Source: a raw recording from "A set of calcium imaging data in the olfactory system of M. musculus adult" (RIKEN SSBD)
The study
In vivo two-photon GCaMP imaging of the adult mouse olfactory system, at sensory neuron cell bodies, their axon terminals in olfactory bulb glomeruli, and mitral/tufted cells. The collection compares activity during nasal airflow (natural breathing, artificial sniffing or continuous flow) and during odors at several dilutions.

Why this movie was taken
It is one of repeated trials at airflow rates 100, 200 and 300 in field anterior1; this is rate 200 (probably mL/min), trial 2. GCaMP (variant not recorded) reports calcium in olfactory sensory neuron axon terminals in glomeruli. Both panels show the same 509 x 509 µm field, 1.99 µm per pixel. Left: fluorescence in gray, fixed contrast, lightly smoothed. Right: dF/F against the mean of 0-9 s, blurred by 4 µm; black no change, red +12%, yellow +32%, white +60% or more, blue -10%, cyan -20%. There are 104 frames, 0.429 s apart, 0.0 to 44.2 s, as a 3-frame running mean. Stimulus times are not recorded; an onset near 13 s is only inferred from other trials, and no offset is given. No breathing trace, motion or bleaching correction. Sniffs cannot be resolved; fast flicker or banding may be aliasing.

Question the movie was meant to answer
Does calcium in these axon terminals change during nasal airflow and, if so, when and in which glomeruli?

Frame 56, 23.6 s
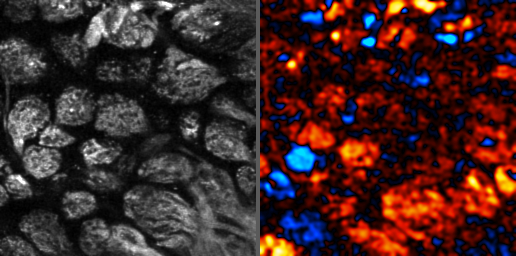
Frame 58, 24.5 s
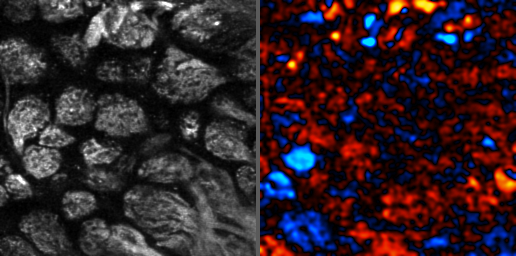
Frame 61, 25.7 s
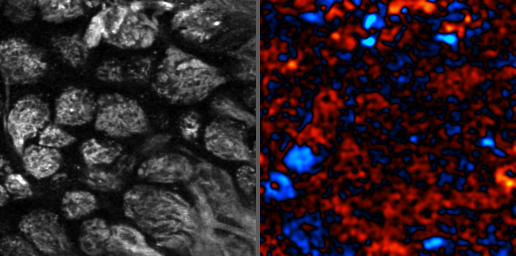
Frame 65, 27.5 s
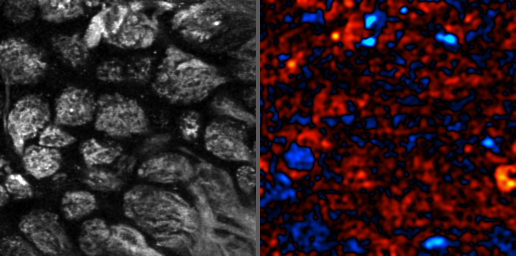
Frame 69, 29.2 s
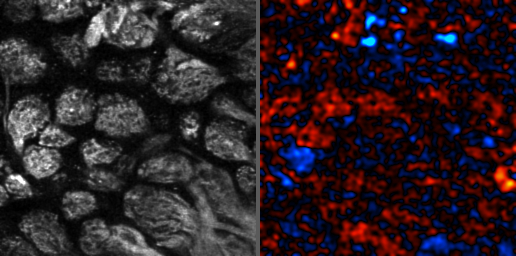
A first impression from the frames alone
Two dips deepen just as excitation collapses, and the large lower-left glomerulus goes from a weak rise to a dip. Frames: the large lower-left glomerulus rises weakly at 14.2 s, is patchy during airflow, then becomes coherently low at 23.6-24.9 s as the corner input falls. The left-edge one is also most clearly low then, and both ease over the next seconds. Inference: either true suppression is masked during airflow by out-of-focus or scattered light from excited axons, or the end of flow brings an undershoot or added inhibition. If masking is right, the number of suppressed inputs is underestimated in conventional analysis.

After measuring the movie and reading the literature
Bright neighbour partly hides one suppressed olfactory cluster
One olfactory input cluster loses calcium signal while air flows through the nose, and its apparent extra drop when the air stops seems to be mostly an edge effect from a bright neighbour plus a change shared across the field.

The question was whether two glomeruli dip further as airflow-driven excitation collapses, and whether this means suppression was hidden during flow.

In this trial the large lower-left glomerulus, outlined whole, does as described: an early rise of about 14%, almost no net change during flow, then -9% just as the excited inputs collapse. The left-edge glomerulus deepens only marginally, in none of the five other trials, and about a tenth of its pixels are near display saturation. The strongest dip, in the bright glomerulus, moves upward at offset in six of six trials. A general 'off' inhibition is therefore unlikely.

The offset drop does not hold up well. Beyond quiet-period variation it occurs in two of six trials. Removing the rim next to the bright corner glomerulus leaves one, the rate-300 trial. There the drop stays large far from the corner, but neutral glomeruli fall too; after subtracting them no trial of six has a drop beyond its quiet range. That last step relies on neutral glomeruli being a fair reference, which is untested.

What remains is simpler. With both corrections the glomerulus is 11 to 16% below baseline during flow in six of six trials, and about equally low just after. So masking is right in outline: the whole-outline trace hides suppression during flow. The mask is not diffuse scatter, because dark tissue round the glomerulus hardly changes and subtracting it does not remove the drop. It is mostly rim overlap plus a rise shared with other glomeruli. Whether that shared rise is weak true excitation, overlap in depth or an optical change cannot be told from one plane, and the cause of the suppression is untested.

Some measurements speak against me. A small early rise survives both corrections in five of six trials. Onset patterns from rate-100 trials predict the offset pattern elsewhere at 28 px from the corner, though not at 36 px. A glomerulus carrying its own fast rise and slow suppression is thus possible; I give it 12%.

Processing matters: outlining across a bright border and dF/F against a dim baseline could produce the apparent event. The 3-frame averaging blurs timing by under a second and cannot create it.

The likely source paper could not be read. The nearest paper opened, PMC7335155, already notes inhibitory responses in OSN glomeruli, for odours. What is left is one glomerulus in one field showing underestimated suppression beside a bright neighbour. I do not extend this to other glomeruli.

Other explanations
1. Diffuse scatter or a uniform pedestal: about 5%. Dark tissue round C changes -0.18 units while C changes -3.34; surround subtraction leaves or enlarges the step. This met the first reader's own refutation test, but dark surround cannot detect rim or in-depth overlap.
2. True fast excitation of C's own axons plus slow suppression: about 20%. For: residual early rise in 5 of 6, onset pattern away from the nearest rim. Against: pattern evidence fades with distance; onset-poor pixels in 300_1 also step -9.9%.
3. New inhibition or undershoot at flow end: about 5-10%. Against: no corrected step in 0 of 6, A moves up in 6 of 6, neither rate-100 trial has a step in C. The raw 300_1 step keeps it from being excluded.
4. Shared whole-field change (weak excitation of many glomeruli, brightness, blood): part of the best explanation. Neutral glomeruli step -8.3% in 300_1, -2.0% in the main movie.
5. Motion or bleaching: unlikely; drift is slow and small, and signals recover.

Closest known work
Nearest opened: PMC7335155 (passages): OSN terminals in OMP-GCaMP3 mice, odours; notes inhibitory responses are more easily detected in glomeruli than cell bodies and names GABAB/D2 suppression of terminals as an alternative. Same: suppressed OSN terminals in glomeruli. Differs: odours, not airflow; no offset dip or masking in the passages read.
PMC13116878 (opened in passages): basal glomerular activity depends partly on airflow; cites inhibited glomeruli. Differs: other sensor, no offset event in passages read.
PMC8270923 (opened in passages): distinct axon activity patterns within one Xenopus glomerulus. Differs: species, sensitivity rather than sign.
PMC5823956 FISSA (search abstract only): out-of-focus light contaminates ROI traces. Same principle; differs in tissue.
Inagaki et al. 2020 was seen only as a citation.
Left as new: only a worked example, one glomerulus in one field, of airflow suppression underestimated beside a bright neighbour.

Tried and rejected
My first version claimed a stronger two-signal account; a check narrowed it. The within-C map correlation of -0.92 included the corner rim; without it -0.77, at 36 px -0.57. The onset-map repeat of 0.71-0.87 likewise fell to 0.38-0.73 and 0.19-0.66. The -0.87 suppression-versus-brightness value reused the same baseline; with baseline from other trials it is -0.78, and any proportional change would give it. Hot/cold pixels: step concentrated in hot pixels in main (-9.0 v -1.7) and 200_1 (-6.5 v +1.1) but not 200_4 or 300_1; no relation for A or B. Regression for additive v proportional steps was too noisy. Three-trace fit descriptive only, R2 0.63-0.89. 1/e recovery times inconsistent, unused. A check failed.

